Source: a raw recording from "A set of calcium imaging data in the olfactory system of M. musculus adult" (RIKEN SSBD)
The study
The authors use in vivo two-photon GCaMP imaging of sensory neurons, their axon terminals in olfactory bulb glomeruli, and mitral/tufted (M/T) cells, comparing activity during nasal airflow and during odors at several dilutions.

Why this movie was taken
It is one full-field recording from an odor series, here phenethylamine 1:1000 (dilution inferred from the file name); the meaning of the final 8 is not stated. The mouse is living and tracheotomized, with artificial sniffing, one cycle per 0.6 s (inferred). GCaMP3 reports calcium in M/T cells (dendrites in glomeruli, inferred). Both panels show the same 509 x 509 µm field, 1.99 µm per pixel. Left: fluorescence, fixed contrast. Right: dF/F against the mean of 48-53 s; black no change, red to yellow to white increase, blue to cyan decrease. There are 88 frames, 0.429 s apart, from 39.9 to 77.3 s of an 81 s recording. Stimulus times are not recorded; onset at about 55 s (near frame 36) is inferred from signal timing in sampled trials. A 3-frame running mean blurs timing; sniffs are not resolved, and flicker may be aliasing. There is no motion or bleaching correction, and detector offset is not subtracted.

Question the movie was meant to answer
Does M/T-cell calcium change around the inferred odor time, and if so where, in which direction and for how long?

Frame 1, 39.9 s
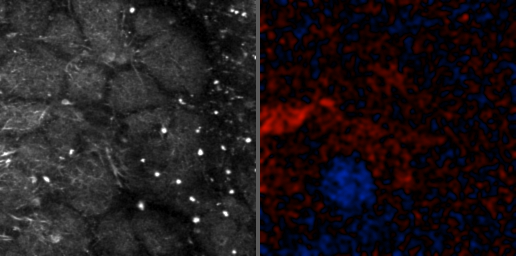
The olfactory bulb is seen here at its glomerular layer, where the axons of sensory neurons expressing the same receptor converge on the dendritic tufts of a small set of mitral and tufted cells. GCaMP3 fills those dendrites, so each tuft shows as a rounded, finely textured domain, roughly 100 µm across, and brighter dendritic strands run between some of them. The dark seams probably hold unlabelled periglomerular cells, glia and vessels; the identity of the bright puncta is uncertain.

Sensory terminals release glutamate, which depolarizes the tufts and lets calcium in, while local interneurons restrain them. In other work, sensory neurons also respond to airflow itself, so artificial sniffing can drive glomeruli without odor. The experiment will ask which glomeruli phenethylamine excites or suppresses on top of that drive; amines are known to engage dorsal TAAR glomeruli.

About 15 s before the inferred odor onset, the tufts are already unequally active. One glomerulus at the field's edge, with a small neighbouring spot, has more calcium than it will at 48–53 s, while a rounded glomerulus nearby has less. Such opposite offsets, confined to single glomeruli, suggest local ongoing activity, spontaneous or airflow-driven, rather than bleaching, though slight tissue movement could contribute.

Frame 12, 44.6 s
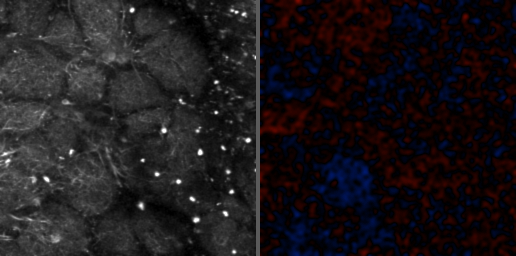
Before the inferred odor onset, M/T tufts in individual glomeruli fluctuate on their own. The edge glomerulus loses most of its extra calcium within about a second, then stays weakly and unevenly above its reference level. This fall is fast enough for calcium clearance and GCaMP3 decay after a brief burst of activity.

The rounded glomerulus starts about 9% low, is already back near baseline by 40.8 s, hovers there with a faint sag near 41.6 s, then drops again at 44.6 s to about 5% low. Its whole tuft dips together while most neighbours barely change, so its M/T dendrites probably share a common drive. In other work, shared sensory input, gap junctions and dendritic glutamate synchronise sister cells. The lows could be pauses in that excitation or periglomerular inhibition; GCaMP3 cannot separate them.

The recovery and second dip argue further against bleaching, and the tissue outlines stay in place, making movement less likely. Aliased sniff-driven activity remains possible. Any odor response must stand out from this background.

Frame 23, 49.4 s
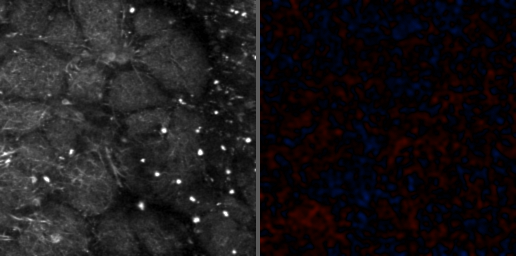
M/T tufts go on fluctuating glomerulus by glomerulus, before the inferred odor onset and with no common rise or fall across the field. The edge glomerulus fires up a second time: nearly back at its reference at 45.1 s, it rises to about 10% above it at 45.9 s across its whole tuft, then loses almost all of that by 46.8 s. A separate brief burst of M/T activity fits this better than slow decay of the first one.

The rounded glomerulus climbs unevenly out of its dip, reaching about baseline at 46.8 s, sagging weakly at 47.6 s, and sitting only slightly low at 49.4 s. Two glomeruli along the lower margin follow different courses: one dips at 46.8–47.6 s and recovers by 48.5 s, while its neighbour goes from slightly low to weakly raised at 46.3 s and again at 49.4 s. This independence suggests that each tuft's balance of sensory drive and local inhibition varies separately, though aliased sniff responses could contribute.

The quieter map from 48 s is partly built in, because these frames help define the reference, so it does not show that activity has settled.

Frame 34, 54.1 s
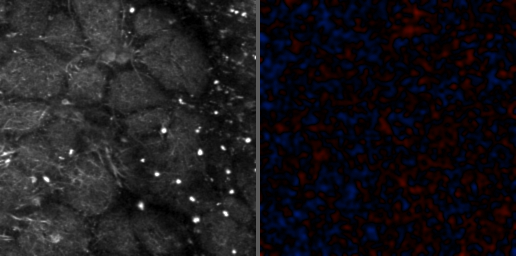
M/T tufts are still fluctuating weakly, with no odor-like response by 54.1 s, just before the inferred onset. One small glomerulus left of centre falls below its reference at 51.1 s, rises above it by 53.2 s and has mostly lost that calcium by 54.1 s. A lower-corner glomerulus goes the other way, from raised at 49.4 s to low at 51.9 s and clearly low at 53.2 s. Another near the upper margin moves from slightly low to weakly raised at 53.2–54.1 s. These opposite courses again suggest separately varying excitation and periglomerular inhibition.

Several adjoining upper-left glomeruli also shift together, weakly up at 50.2 s and down at 51.1 s. Shared airflow drive could do this, but so could aliased sniffing or slight focus movement, since the change is faint and poorly confined to tufts.

The last two frames fall after the reference window yet remain near baseline, so a response must be larger or longer-lasting to be convincing.

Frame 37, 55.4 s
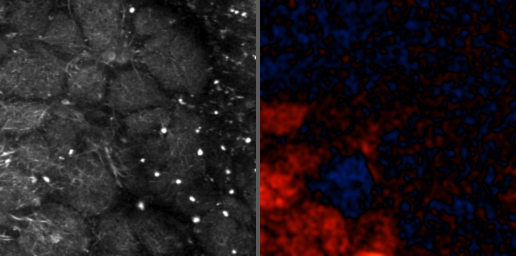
M/T tufts now respond together at the inferred odor onset. Between 54.9 and 55.4 s, calcium rises in a group of neighbouring glomeruli in the lower left of the field, by 10–20% in the tufts at the left edge and lower margin. Sensory axons there are probably releasing enough glutamate to drive sister M/T dendrites together. The elongated left-edge glomerulus is faintly raised at 54.9 s, but the running mean could create that lead.

The glomeruli above these show no change yet, and the limit runs straight across the field rather than along any anatomical border. The likeliest reading is that the odor response began partway through a scan, after the upper rows had been recorded. In two repeat trials of the same odor, upper-margin, central and large left-edge tufts are already rising in this same frame, so this is not evidence of selective recruitment.

One rounded glomerulus among the excited ones falls about 5% below its reference across nearly its whole tuft. Its M/T cells may be inhibited by periglomerular or short-axon cells recruited by excited neighbours, or may have lost airflow-driven excitation, but the dip is no larger than its fluctuations before odor. The sharp boundary between opposite signs, with tissue outlines in place, argues against movement.

Phenethylamine is the likely trigger, though a change in airflow remains possible, and the pattern alone cannot identify TAAR glomeruli.

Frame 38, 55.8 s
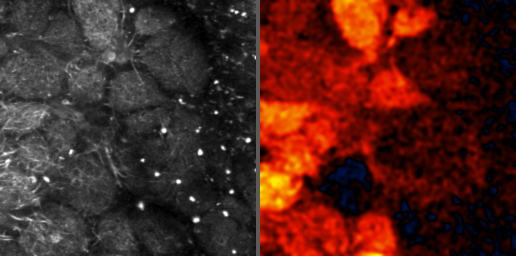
M/T excitation now covers both upper and lower glomeruli. The left-edge tufts gain more calcium, while a large glomerulus at the upper margin, its smaller neighbour and a central one rise by 30–50% across their whole tufts. Their apparent delay behind the lower tufts is probably set by row-by-row scanning: in two repeat trials these upper glomeruli do not trail by a full frame. A rounded body at the large tuft's base rises too, probably a tufted-cell soma firing with its dendrites.

One lag cannot be a scan effect, because the tufts lie side by side in the same rows. The tapered tuft next to the large upper-margin one has gained under 10% while that one has gained nearly 50%, and it is also slower in both repeats. Lower receptor sensitivity, later sensory input or early inhibition could delay its M/T cells.

The upper-left tufts and the glomerulus just left of the central one rise by about 15–20%, perhaps from modest sensory drive, out-of-focus dendrites or airflow. The far right stays near baseline, so the response remains uneven.

The rounded glomerulus is back near its reference on average, with only patches below it. Light from its active neighbours could partly mask a deeper low; it clearly does not share their excitation.

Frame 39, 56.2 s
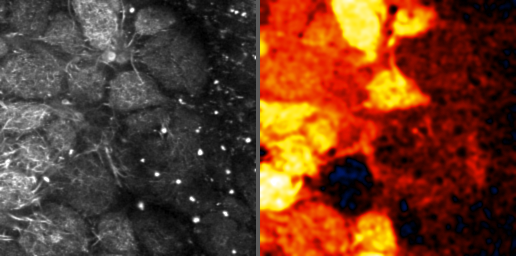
M/T excitation deepens sharply: the lower left-edge tuft passes 120% above reference, the large upper-margin tuft reaches about 100%, and the central tuft and a small lower-margin one about 70–80%. The slower tapered tuft is now joining, going from under 10% to about 50% in one frame. Each fills to its own boundary and several also brighten in the raw fluorescence, as expected if sensory input depolarizes sister dendrites together. Calcium and GCaMP3 signal probably build up over successive sniffs, although the running mean could turn a sudden step into this ramp.

The body at the large tuft's base and a thin process reaching the central tuft rise too, so calcium probably enters with spikes travelling through M/T dendrites. Upper-left tufts gain moderately, and the large upper-right glomerulus rises weakly, by about 13%. Only the far right stays close to baseline, so recruitment is graded rather than confined to the left.

The rounded glomerulus stays near its reference, with its core slightly below, although its neighbours are much more active. Its M/T cells therefore get little excitation from this odor, or inhibition cancels what they get; stray light from the neighbours could hide a deeper fall.

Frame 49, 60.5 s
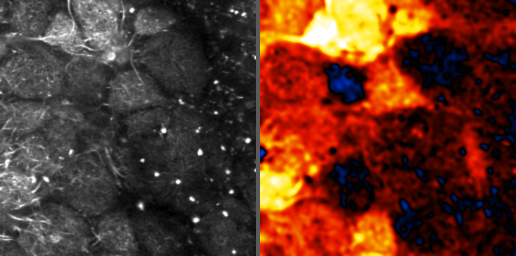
The M/T response has split into sustained excitation, fading excitation and delayed suppression, each following glomerular borders. A tapered tuft beside the large upper-margin one goes from moderate to the top of the display range by 56.7–57.1 s, along with its emerging dendrites. Both remain high at 60.5 s, probably longer than GCaMP3 decay alone could sustain, so excitation is presumably continuing. The central tuft instead peaks around 56.7–57.1 s and halves by 60.5 s, and the upper left-edge tufts fade faster, while the lower left-edge tuft holds on longer. Receptor adaptation, presynaptic inhibition of sensory terminals or a falling odor supply could cause this.

The glomerulus just left of the central tuft reverses: raised nearly 30% until 56.7 s, it falls to baseline by about 57.5 s and is below reference from 58.4 s, reaching about 8% low. The large upper-right glomerulus follows the same course in miniature, peaking about 16% up at 56.7 s and sinking to barely below reference. The rounded one stays near or slightly under its reference.

The suppressed tufts must have held some calcium beforehand. Inhibition recruited by active neighbours could lag their excitation this way. Loss of sensory drive is at least as plausible: in other work, M/T suppression was nearly always matched by reduced glutamate input to the same glomerulus (PMC8059884).

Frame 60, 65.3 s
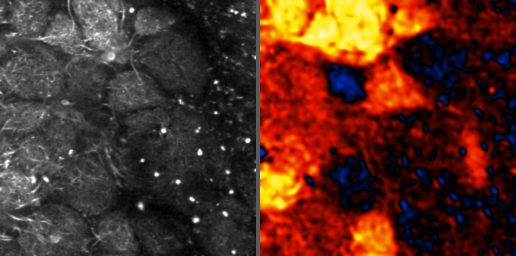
M/T activity has settled into a slowly shifting pattern about 10 s after the inferred onset, with excited and suppressed tufts still side by side. The tapered tuft slips from its near-maximal level and the lower left-edge tuft loses some calcium, while the large upper-margin tuft holds. Such gradual decline fits partial adaptation of receptors or sensory terminals, with the odor probably still present.

The upper-left corner glomerulus does the opposite, climbing from about 60% to 85% above reference, mostly between 61.4 and 64 s, and staying there. Because its tapered neighbour is fading, stray light or a field-wide rise in odor supply explains this poorly; slow sensory recruitment or lifting inhibition is more likely. The same slow climb in two repeat trials makes it a property of this glomerulus's response.

The glomerulus left of the central tuft stays clearly suppressed, so inhibition or lost drive persists about as long as excitation. The rounded one stays only slightly low, mainly in its core, and its depth alternates between frames, possibly from aliased sniffing. A narrow strip on the right stays moderately raised, by about 30%; its source is unclear.

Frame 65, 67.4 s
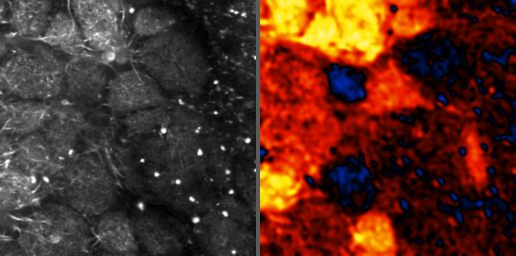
M/T activity largely holds its odor-period pattern about 12 s after the inferred onset, so excitation and suppression are both still being maintained. The large upper-margin, tapered, upper-left corner and lower left-edge tufts stay strongly active, while the central tuft loses a little more calcium, continuing its earlier adaptation-like fade. The glomerulus to its left remains clearly suppressed.

The rounded glomerulus varies more: its suppression thins to a patchy trace by 66.6 s, then deepens across much of the tuft by 67.4 s, though only to a few per cent. The lower left-edge tuft stays bright throughout, so stray light from it explains this poorly. Inhibition, or residual airflow drive, is probably waxing and waning there, although aliased sniffing could create a swing of about this length.

Just above it, a small rounded tuft holds about 25% above reference, evenly out to its own border by 66.6–67.4 s. It is the remainder of a much stronger response, near 95% at 56.7 s, so it reflects that glomerulus's own drive, now largely adapted, rather than diffuse out-of-focus light.

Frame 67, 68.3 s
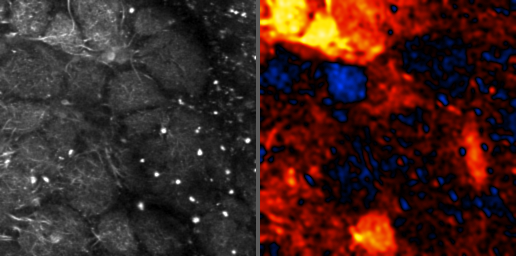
M/T excitation collapses across much of the left field about 13 s after the inferred onset, probably because odor delivery, and with it sensory glutamate release, has ended. The lower left-edge tuft falls from strong to weak within about 0.9 s, the large upper-margin tuft and the central one also lose calcium, and the elongated left-edge tuft gives up most of what it still held. This resembles GCaMP3 decay after drive stops, though the running mean could stretch an even sharper drop. In two repeat trials the collapse comes within about half a second of the same time, as expected if the odor protocol sets it; a change in airflow remains possible.

The upper-left corner, tapered and lower-margin tufts stay active, perhaps through receptors sensitive enough to respond to residual odor or through prolonged M/T firing; in other work, glutamate input to some glomeruli also returns only slowly after odor ends (PMC8059884). The modestly excited large glomerulus at the left edge below them drops past baseline, suggesting post-excitatory inhibition or lost airflow drive.

Suppression also diverges. The glomerulus left of the central tuft sinks further, to about 15% low, partly perhaps because less stray light masks it, while the rounded one weakens to scattered traces. Fading stray light would not raise the latter, so its inhibition is probably easing as neighbours quieten, although it fluctuated earlier too.

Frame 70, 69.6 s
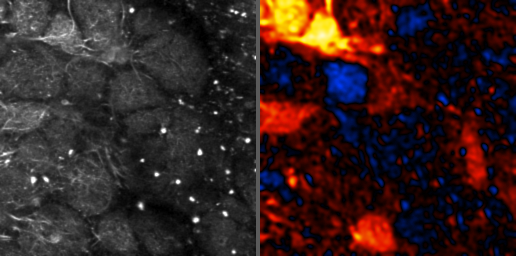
M/T activity keeps shutting down tuft by tuft, but one glomerulus now turns back on about 14 s after the inferred onset. The large upper-margin tuft drops from strong to patchy calcium by 68.7–69.1 s, leaving mainly the region at its base active. Its smaller neighbour slips below reference by 69.1 s, as inhibition outlasting excitation or lost airflow drive would do. The corner and tapered tufts remain strongly active, so the end of drive is not uniform.

An elongated left-edge glomerulus rises faintly at 69.1 s and strongly across its tuft by 69.6 s, brightening in raw fluorescence too. It had peaked at onset, sagged through the odor period and lost most of its remaining calcium at the collapse, so this is a second rise. In two repeat trials it returns at almost the same time, within about half a second. That makes an odor-off response or release from inhibition much more likely than chance spontaneous firing, though ongoing drive released when the odor ends would look the same. The large glomerulus above it, driven below reference at the collapse, is only now climbing back toward baseline.

The rounded glomerulus reaches about baseline, supporting easing inhibition, and the large upper-right one recovers. The glomerulus left of the central tuft stays clearly suppressed, so its inhibition or lost drive outlasts much of the surrounding excitation.

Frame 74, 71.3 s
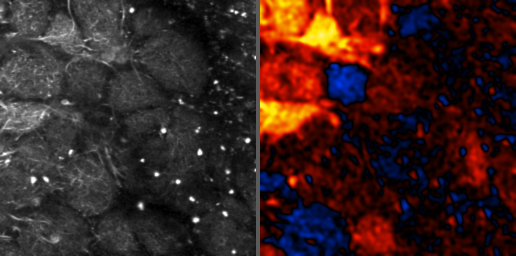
M/T activity is being redistributed about 15–16 s after the inferred odor onset, with two left-edge glomeruli gaining excitation as another loses calcium. The elongated tuft keeps climbing after 69.6 s, rapidly to 70.4 s and then more slowly, along with a thin process at its tapered end, so its dendrites are probably spiking repeatedly. The large tuft above it goes from slightly low to weakly raised by 70.0 s, then rises to about 20% across its width by 71.3 s and brightens in raw fluorescence. Both rises recur at about this time in two repeat trials of the odor. Odor-off sensory input, rebound from inhibition, or airflow-driven activity released when the odor ends could drive them; unrelated spontaneous firing could not easily repeat this way.

The large lower-left-corner tuft instead drops below reference from 70.4 s and deepens, as it also does in the repeats, probably through recruited inhibition or lost ongoing drive. The small active tuft beside it fades, and the upper-left corner tuft declines partly. The glomerulus left of the central tuft stays suppressed to its sharp border despite its newly active neighbour, so this excitation remains glomerulus-specific.

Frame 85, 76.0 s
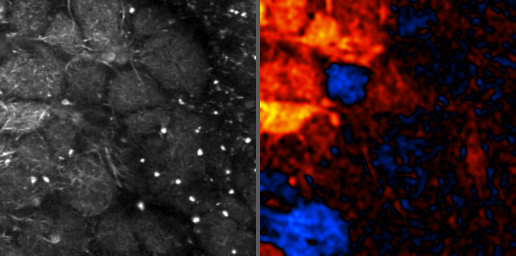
M/T activity holds a new, uneven pattern about 17–21 s after the inferred odor onset, rather than returning evenly to baseline. The elongated left-edge tuft peaks around 73.0 s and then declines slowly and unevenly. The large tuft above it has stopped climbing and stays level, about 20–27% above reference, so the two late responses differ in course even though they began close together. The tapered tuft fades to moderate, too slowly for GCaMP3 decay alone, probably because sensory drive or firing is tapering off.

The large upper-margin tuft, patchy since the earlier collapse, gains only slightly, to about 20% by 76.0 s. The body at its base changes much more, from about 10% to over 25% between 73.0 and 76.0 s, and does so in two repeat trials too. This cell is probably spiking again, through recovering airflow-driven input or rebound from inhibition, while most of the tuft's other dendrites stay modestly active.

The small lower-margin tuft is nearly at baseline by 73.0 s. Beside it, suppression of the lower-left-corner tuft deepens to nearly 20% by about 74.5 s and persists, so stronger inhibition or lost ongoing drive outlasts the odor response. The glomerulus left of the central tuft also remains suppressed. These opposite courses argue against bleaching.

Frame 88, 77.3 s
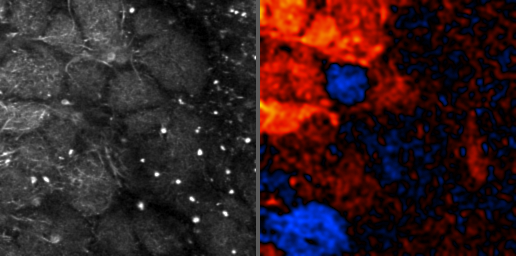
M/T activity still has not returned to its reference pattern by the last frame, about 22 s after the inferred odor onset. The elongated left-edge tuft loses calcium steadily, from about 60% to 40%, with its tapered end, so its late firing is probably slowing; two repeat trials show the same decline. The large tuft above it becomes slightly patchier but stays about 20% raised. The large upper-margin tuft stays active.

Suppression is lifting selectively: the small glomerulus beside the upper-margin tuft rises almost to baseline by 77.3 s, probably as inhibition wanes or airflow drive returns. The rounded glomerulus goes weakly above reference in the last frame, which the repeats do not show, so this is probably one of its spontaneous swings. The glomerulus left of the central tuft and the lower-left-corner one remain clearly low.

Overall, M/T calcium changed in both directions from about 55 s, mostly on the left. Much excitation ended near 68 s, but some suppression and later excitation outlasted it. The grouped onset, the shared collapse and the late rises and falls all recur at nearly the same times in the repeats, so they belong to the odor protocol rather than to spontaneous activity. Without recorded stimulus times or an airflow-only trial, though, odor and airflow changes cannot be fully separated.

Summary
In the olfactory bulb, receptor-specific sensory axons excite M/T dendritic tufts glomerulus by glomerulus, while local interneurons can restrain them. GCaMP3 reports the resulting calcium. From 39.9 to 54.1 s, single tufts fluctuated independently by up to about 15%, probably through spontaneous or airflow-driven input. At 55.4–56.2 s, left, upper-margin and central tufts rose together; the lower ones seemed to lead, but scan timing explains that. The tapered tuft truly lagged its neighbour. The large upper-right glomerulus rose weakly and briefly, and the far right stayed near baseline.

By 60.5 s the tufts had diverged: some held their calcium, the central one faded, and the glomerulus to its left fell below reference after a brief rise. Much excitation collapsed near 68 s, probably as sensory drive ended. Corner and tapered tufts outlasted it, the elongated left-edge tuft reactivated at 69.6 s, the large tuft above it followed by 71.3 s and then stayed level, and the lower-left-corner tuft became suppressed from 70.4 s. At 77.3 s several tufts were still away from reference.

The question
Yes, M/T calcium changes around the inferred odor time. Excitation begins at 54.9–55.4 s, mainly in left, upper-margin and central glomeruli, and lasts about 13 s in many tufts (55.4, 60.5 and 68.3 s). Suppression is clearest left of the central tuft, from 58.4 s through 77.3 s, at about 8% and then 15% below reference. The upper-right glomerulus is barely low at 60.5 s and recovered by 69.6 s. The rounded glomerulus is not excited, but its dip of a few per cent (55.4 s) is no larger than its own swings before odor (39.9 s), so it is weak evidence in this trial. Two repeat trials reproduce the onset, the collapse and the late changes at 69.6–77.3 s at nearly the same times, which ties them to the odor protocol. Recorded stimulus times and an airflow-only control are still missing, so odor and airflow are not fully separated.

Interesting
1. The glomerulus left of the central tuft is briefly excited, then suppressed beyond the main response. Delayed lateral inhibition could do this, but so could lost sensory drive; in other work, M/T suppression nearly always came with reduced glutamate input (PMC8059884). The reversal is clear and repeatable; the mechanism is uncertain. Imaging glutamate or sensory terminals alongside M/T calcium, then blocking GABA receptors locally, would separate these.

2. The elongated left-edge tuft, active before odor at 39.9 and 45.9 s and strongly excited at onset, reactivates at 69.6 s. Its return at almost the same time in two repeats makes an odor-off response, rebound, or release of its ongoing activity when the odor ends more likely than chance firing. Varied odor duration and blank trials would test whether it follows offset.

3. The lower-left-corner tuft switches from excitation (55.4 and 60.5 s) to deep suppression by 77.3 s, as it does in both repeats. Post-excitatory inhibition, intrinsic after-hyperpolarization or lost baseline drive could explain it. The switch is clear, the cause a guess. Longer recordings, cell recordings and interneuron silencing would help.

